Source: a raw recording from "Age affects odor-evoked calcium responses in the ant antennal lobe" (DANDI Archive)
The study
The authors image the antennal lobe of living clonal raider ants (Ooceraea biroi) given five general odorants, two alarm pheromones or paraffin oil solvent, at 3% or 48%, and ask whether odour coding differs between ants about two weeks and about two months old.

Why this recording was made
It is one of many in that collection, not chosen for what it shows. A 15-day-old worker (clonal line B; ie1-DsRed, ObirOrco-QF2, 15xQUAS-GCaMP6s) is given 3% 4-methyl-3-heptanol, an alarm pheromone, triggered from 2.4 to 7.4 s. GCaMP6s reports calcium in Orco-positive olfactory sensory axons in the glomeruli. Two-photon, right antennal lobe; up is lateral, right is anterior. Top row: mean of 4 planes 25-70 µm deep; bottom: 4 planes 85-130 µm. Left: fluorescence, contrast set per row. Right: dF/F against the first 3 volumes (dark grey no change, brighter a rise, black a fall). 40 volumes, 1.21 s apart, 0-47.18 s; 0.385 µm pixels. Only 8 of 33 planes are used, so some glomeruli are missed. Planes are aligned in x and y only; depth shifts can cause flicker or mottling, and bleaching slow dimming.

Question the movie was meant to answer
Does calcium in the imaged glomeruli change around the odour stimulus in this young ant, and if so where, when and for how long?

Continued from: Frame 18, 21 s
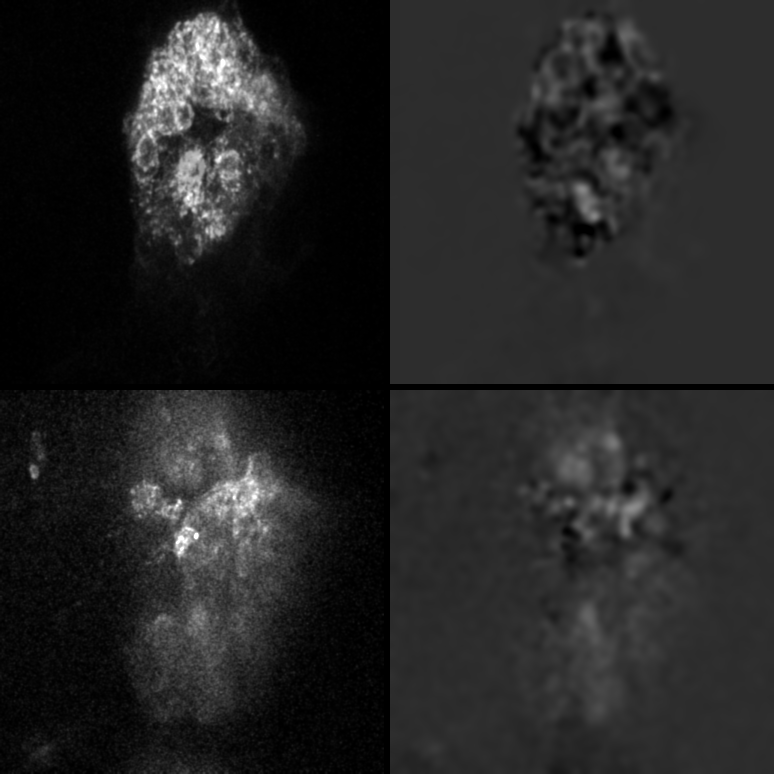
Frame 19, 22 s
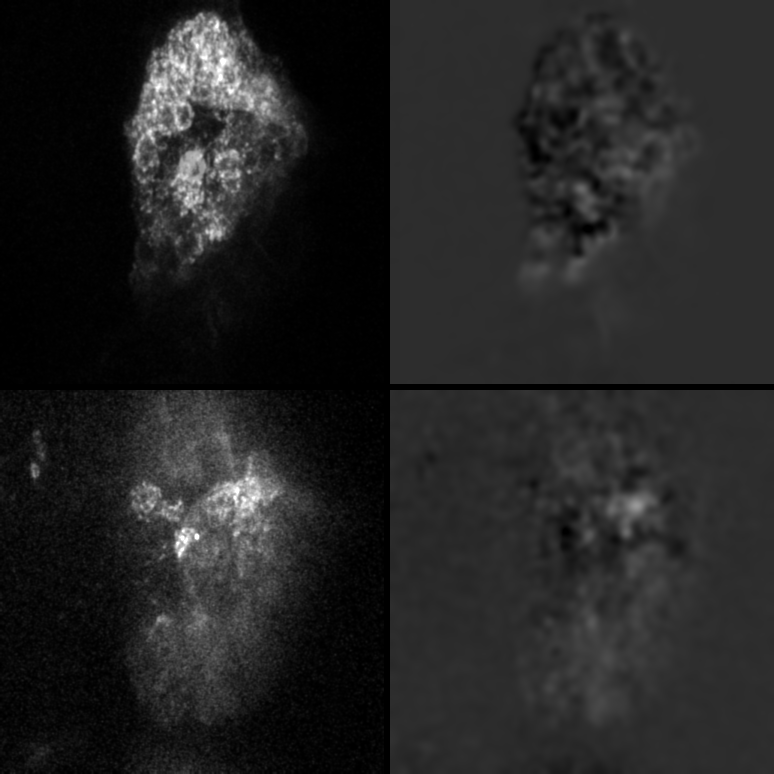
The sensory axons still show no convincing odour response, about 14 s after the pulse, and two of the signals followed at 21 s lose strength. The elongated rise just medial to the bright rounded glomerulus nearly halves and breaks up within one volume, while the paired deep patches lateral to the strand nearly vanish as their outlines sink back into haze. Falling presynaptic calcium could dim them, but axon terminals and thin fibres also come into view at the superficial lobe's medial edge. Faint rises appear there, along the anterior margin and in the ring-shaped glomerulus beside it, the combination seen at 8 and 12 s. One shift or tilt in depth would link these changes, so my suggestion that the tissue had settled at an offset was premature.

The deep rise at the strand's anterior end persists and regains a little strength as a compact core, making it the hardest signal to dismiss. Yet the terminals there have again condensed from a branched arc into a denser patch, so late receptor input remains unproven.

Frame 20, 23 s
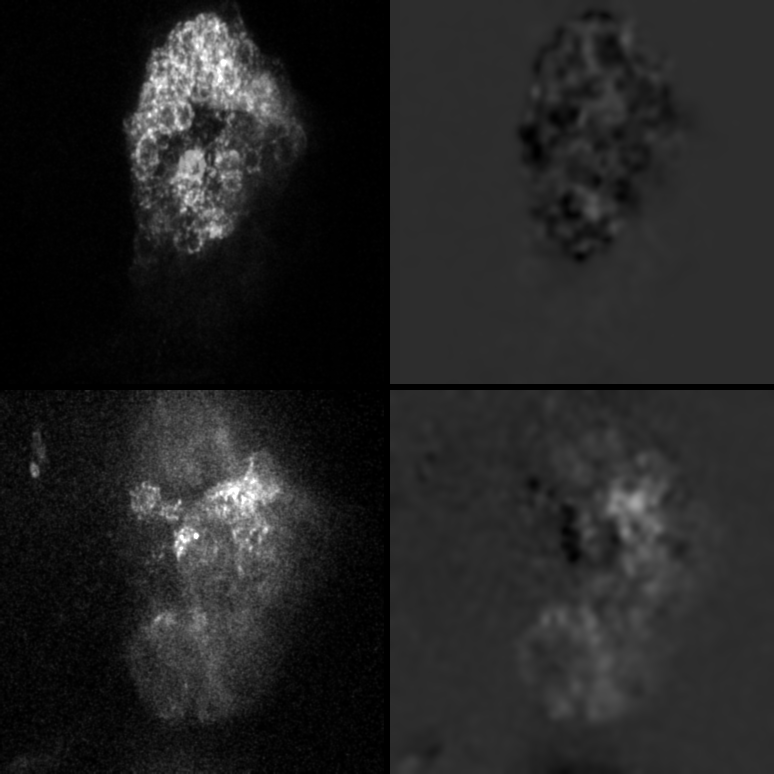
The sensory axons still show no convincing odour response, nearly 16 s after the pulse. The faint rises along the superficial lobe's anterior and medial margins vanish within one volume, as the fibres and terminals beyond the medial edge fade and rings at the medial end and in the lateral cap sharpen. This reversal supports the shift or tilt in depth proposed at 22 s. The candidate just medial to the bright rounded glomerulus shrinks to a weak patch that fills no glomerulus.

The deep rise at the strand's anterior end persists and spreads medially. Sustained calcium entry there cannot be excluded, but the spread matches a clump of terminals that has newly come into view below the strand, which itself is again a smoother band. Further medially, a large rounded outline emerges from haze with a faint rise along its rim. It is much larger than the neighbouring glomeruli, so it is probably a tissue border coming into these planes rather than one receptor's input.

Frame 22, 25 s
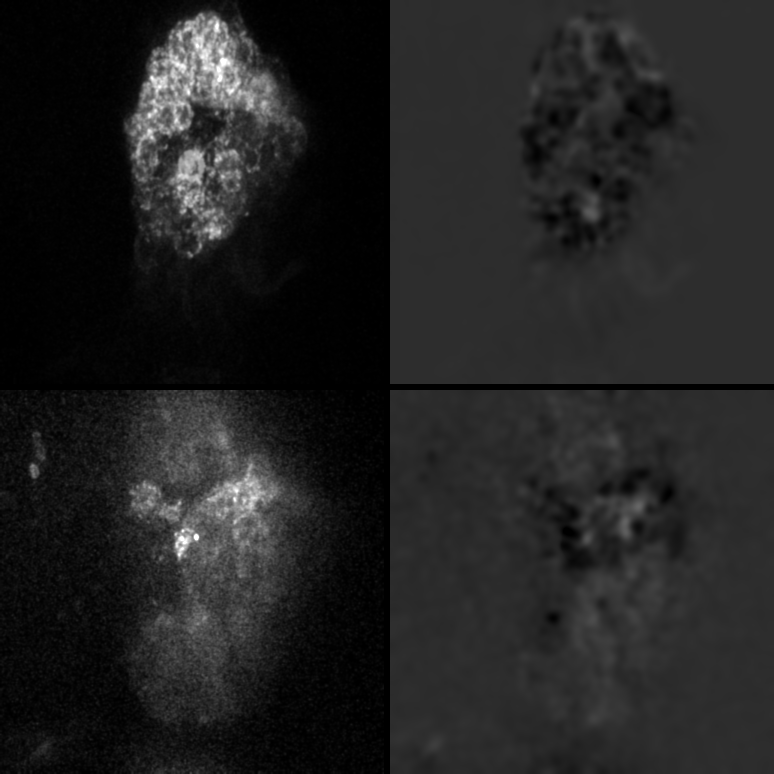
The sensory axons still show no convincing odour response, 18 s after the pulse. The deep rise at the strand's anterior end, the most persistent candidate, weakens over two volumes from a broad patch to a small core hemmed in by falls. Calcium clearing from terminals could produce the decline, but the terminal clump medial to the strand blurs and the large rounded outline further medially sinks back into haze over the same volumes. Loss of all three together supports tissue leaving these depths, and weakens the case for sustained input spreading medially at 23 s.

In the superficial lobe, a fall at the anterior shoulder deepens at 24 s and holds at 25 s, when it is about as deep as at 17-18 s. Reduced presynaptic calcium is possible, but the fall has no clear glomerular border, and a looped fibre beyond the lobe's edge reappears at 25 s, as at 2, 7 and 8 s. The candidate medial to the bright rounded glomerulus remains a compact patch among falls. A returning depth shift or tilt is likelier than delayed inhibition.

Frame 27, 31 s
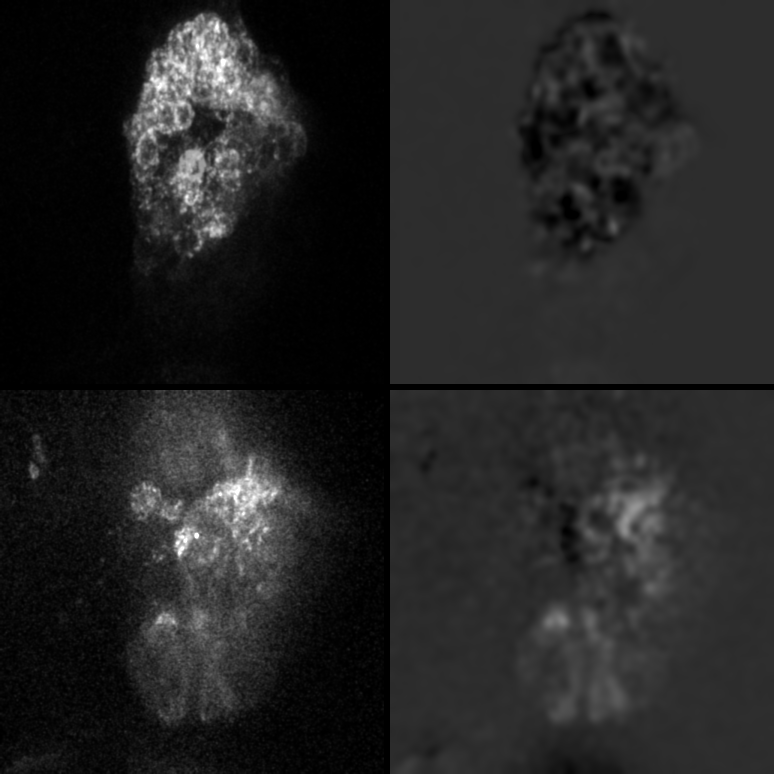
The sensory axons still show no convincing odour response, about 24 s after the pulse, although the deep rise near the strand's anterior end is now at its broadest since 15 s. At 27-28 s only a small core is left, centred about 9 µm posterior-medial to the earlier one; the rise expands at 29 s, contracts at 30 s, then returns to the old site and spreads medially at 31 s. Renewed calcium entry could do this, but the strand gains dense, branching terminals below it each time it expands. In step, the large rounded outline further medially appears faintly at 29 s, recedes, then returns sharply with longitudinal streaks and a bright cap, where the posterior-medial spot had been lost at 25 s. Structures so unlike single glomeruli arriving together suggest that tissue is moving into these depths in repeated bouts, perhaps with the ant's own movements.

The superficial lobe keeps switching too. At 27 s the ring-shaped glomerulus anterior to the bright rounded one rises over most of its area while the anterior-shoulder fall nearly disappears and the medial candidate is at or below baseline; by 29-30 s all three have reversed. The candidate then breaks up within one volume, unlike sustained receptor input.

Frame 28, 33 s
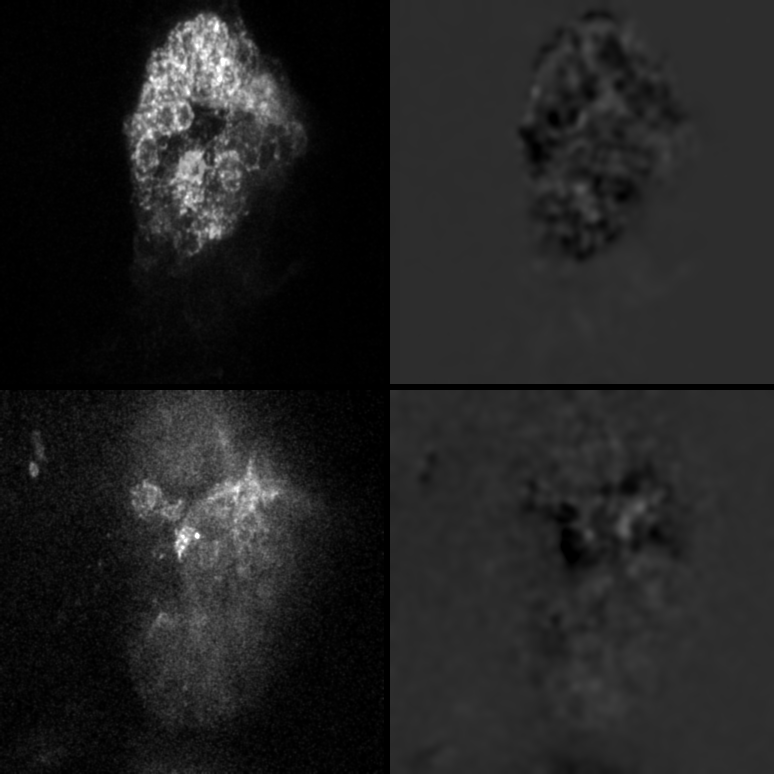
The sensory axons still show no convincing odour response, about 25 s after the pulse, and the broad deep rise of 31 s collapses within one volume. Only a small core just posterior-medial to the strand's anterior end stays clearly raised, where it was at 27-28 s, now flanked by falls. Calcium clearing could dim terminals this fast, but it should leave their resting outlines visible. Instead, the branching terminals below the strand blur, the strand becomes a smoother, star-shaped band, and the large rounded structure further medially loses its streaks and most of its bright cap. This supports the bouts of depth movement proposed at 31 s.

In the superficial lobe, faint fibres return beyond the medial edge, pairing with deep loss as at 25 s, so both depths probably shift together. The ring of terminals anterior to the bright rounded glomerulus sharpens without a glomerulus-filling rise, and falls at the medial end ease. The persistent core could still include some late calcium entry, but it changes with the tissue around it.

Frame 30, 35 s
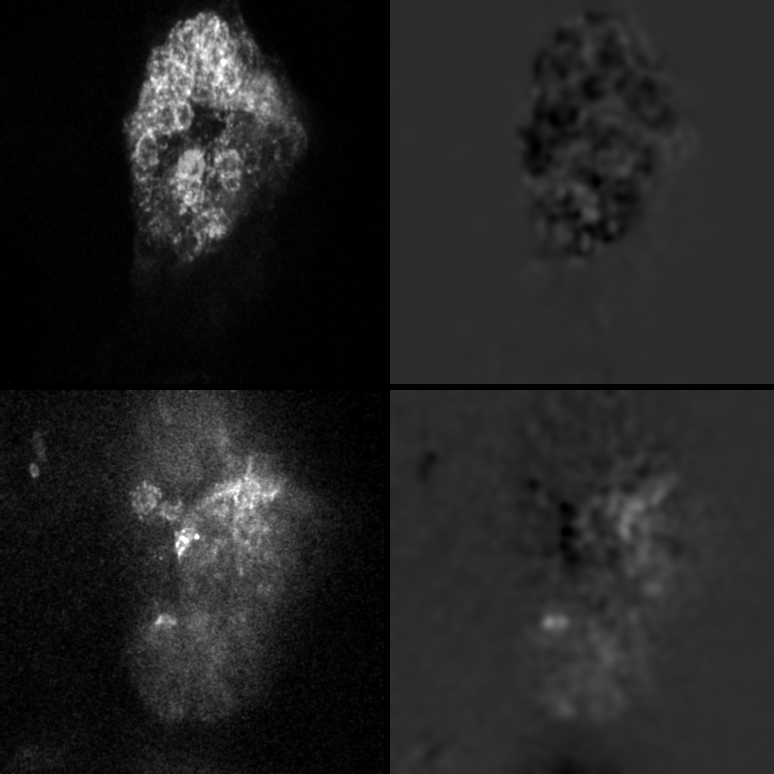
The sensory axons still show no convincing odour response, about 28 s after the pulse. The deep rise near the strand's anterior end stays a narrow core among falls at 34 s, then within one volume broadens along the strand and medially. A fresh burst of calcium could brighten terminals this fast, but the strand thickens and branching terminals reappear below it. The large rounded structure further medially regains its bright cap in the same volume, while the fall beside the strand's anterior end largely disappears. This repeats the 31 s pattern, so another bout of depth movement is likelier than renewed receptor input.

In the superficial lobe, the ring-shaped glomerulus anterior to the bright rounded one brightens at 34 s over about half its area, less than at 7, 12-13 or 27 s, and fades to a faint trace at 35 s. The ring at the medial tip sharpens and blurs in step, and faint fibres beyond the medial edge also vanish. Brief spontaneous firing in that glomerulus remains possible, but shared timing and repetition favour movement.

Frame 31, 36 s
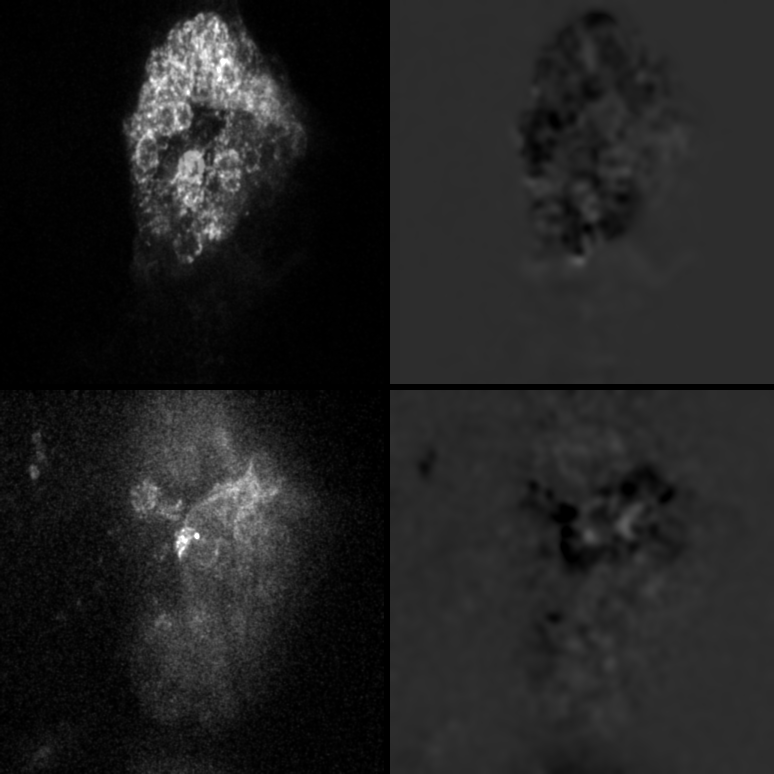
The sensory axons still show no convincing odour response, about 29 s after the pulse, and the deep rise that broadened at 35 s collapses again within one volume. The site at the strand's anterior end, raised from 13 s onwards, is close to baseline, as it nearly was at 34 s. Only a narrow core about 9 µm posterior-medial to it stays up, with a small spot further posterior-medially, while falls spread around both. Calcium clearing should return terminals toward baseline; it would not by itself push their surroundings below it. The branching terminals below the strand blur, the strand becomes smooth and star-shaped, and the large rounded structure further medially loses its bright cap, whose rise turns into a fall. This closely repeats 33 s, so tissue has probably swung back out of these depths.

In the superficial lobe, the ring of terminals at the medial tip sharpens with a thin rise along its edge, and faint fibres reappear beyond it. That pairing again favours movement shared by both depths. The persistent core could still hide some calcium entry, but nothing in this trial links it to the odour.

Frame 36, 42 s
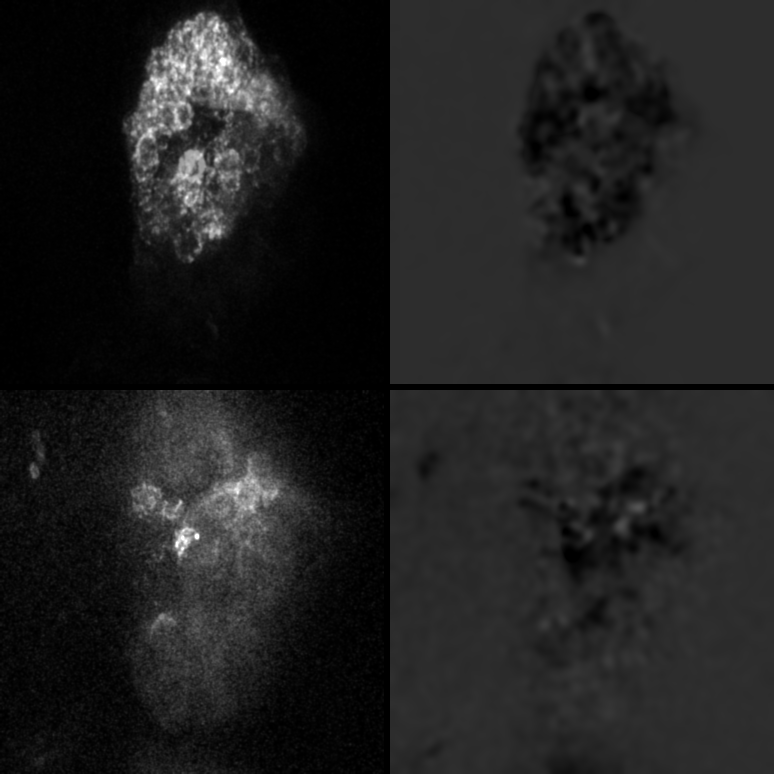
The sensory axons still show no convincing odour response, about 35 s after the pulse. In the superficial lobe, the candidate just medial to the bright rounded glomerulus stays within about 8% of baseline from 38 to 40 s, jumps to nearly +30% at 41 s and is gone one volume later. A short spontaneous burst is possible, but rises and falls strengthen across the whole lobe at 41 s and ease together. Their arrangement closely repeats that of 6 s, although no odour is present now. This ties the candidate to a depth the tissue revisits and weakens its claim to have been an odour response during the pulse.

By 42 s the deep strand has changed from a smooth star into clumped, partly ring-like terminals, as at 13 and 16 s. Its anterior end, strongly raised from 13 s, now shows only small spots among falls, so sustained receptor input looks still less likely. The large rounded structure shows its cap again, while a faint fibre appears beyond the superficial medial edge. That combination means the simple pairing of superficial fibres with deep loss does not always hold; tilt or deformation probably accompanies depth movement.

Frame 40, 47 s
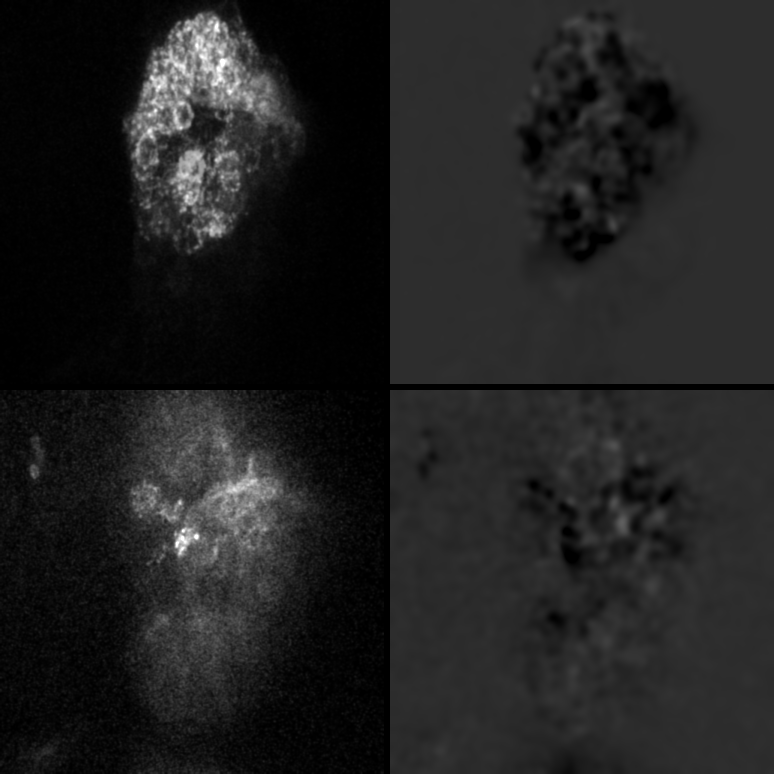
The sensory axons end the recording, 40 s after the pulse, without a convincing odour response. Superficial rises along the anterior margin and medial edge appear together at 44 s, vanish at 45 s, partly return at 46 s and give way to falls by 47 s. Calcium bursts in unrelated glomeruli could coincide, but margins on opposite sides coming and going together better fit continued tilt or depth movement, and the final volume again resembles the lobe at 6 s. The deep strand changes from clumped terminals to a thin, smooth band over diffuse, finely branched terminals, while the large rounded structure loses its cap. Only a small core posterior-medial to the strand's anterior end stays raised.

Falls now outnumber rises across the superficial lobe, by about 9% on average. They ignore glomerular borders, and the small labelled body posterior to the lobe has dimmed steadily by a similar amount or more, so bleaching together with depth offset is likelier than widespread inhibition.

This trial therefore shows no identifiable recruitment by 3% 4-methyl-3-heptanol. It does not show that the ant failed to detect it: a responding glomerulus may lie in the 25 planes not shown, or a weak response may be hidden by movement.

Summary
Orco-positive sensory neurons carry odour signals from the antenna into antennal-lobe glomeruli, where GCaMP6s reports calcium in their axons. Axons sharing a receptor generally converge on one glomerulus, so receptor activation should brighten specific glomeruli as units.

Here the axons form a superficial lateral cap and medial cluster, with sparser terminals deeper. From 0 to 2 s they showed only background variability. During the pulse (2.4-7.4 s) two superficial sites rose: a patch just medial to the bright rounded glomerulus (about +25% at 4 s, baseline at 5 s, +33% at 6-7 s, baseline at 8 s) and the ring-shaped glomerulus anterior to it (about +14% at 7 s). Neither stayed up, and both rose again long after the odour had ended.

Later signals were larger. A deep rise at the strand's anterior end jumped to about +50% at 13 s, peaked near +80% at 15 s, broadened again at 31 and 35 s, and was close to baseline between those bouts by 34-36 s, leaving a small core about 9 µm away. It changed as terminals and other tissue came into or left view, so repeated depth movement probably explains most of it. By 47 s falls outnumbered rises across glomerular borders, probably through bleaching and depth offset.

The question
Partly. The sensory axons show no convincing calcium response to 3% 4-methyl-3-heptanol in these planes, so I cannot assign a place, onset or duration. The 4-8 s volumes cover the expected window. The medial patch is the best-timed candidate and keeps its place at 6-7 s, but it returns at 10, 15, 21 and 41 s, strongest at 15 and 21 s, and it follows the mottling in the rest of the lobe; the 6 s arrangement of rises and falls recurs at 10, 41 and 47 s. The ring-shaped glomerulus rises again at 12-13, 21-22, 27 and 34 s, and its changes too are largely predicted by the rest of the lobe. In another trial of the same odour in this ant, the matching medial site did not rise. A small residual response under the movement cannot be excluded. The deep rise starts about 6 s after the pulse and follows changing structure. A deep fall along the edge of the compact bright cluster first appears at 6 s and is strong from 10 s to the end; inhibition is possible, but so is depth offset. Weak responses, or responses in the 25 unused planes, remain possible. One trial cannot establish insensitivity.

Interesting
1. Many superficial glomeruli have labelled rims (10 and 16 s), whereas the bright rounded one looks filled throughout. In hornets, single sensory axons end as claws in a glomerulus's outer rim (PMC5469875). Here the filled glomerulus's axons may penetrate more deeply, express more GCaMP6s or have higher resting calcium. I am fairly sure of the contrast, unsure of the cause. Co-staining axons, synapses and GCaMP in whole lobes would test this.

2. The deep fall along the compact bright cluster is steadier than most signals, and it begins during the pulse. It could reflect reduced spontaneous firing, bleaching or a lasting offset. Confidence in suppression is low, because the fall hugs the edge of a bright structure and the cluster itself darkens in the repeat trial. Solvent-only and no-laser-rest trials, with full depth registration, would separate these.

3. Tissue seems to enter the deep planes in bouts (15, 23, 29, 31 and 35 s), bringing in the large rounded structure. The ant's muscles or gut may move the brain, and pheromone arousal might alter this. Similar deep rises follow the trigger in two other trials of this ant, larger and lasting over 20 s with the same odour, weaker and earlier with 4-methyl-3-heptanone, so a stimulus-linked movement or slow response is worth testing. I am fairly confident in movement; an odour link is speculative, since movement probably began before the pulse. Simultaneous body video and a calcium-independent marker, across odour and solvent trials, would test it.

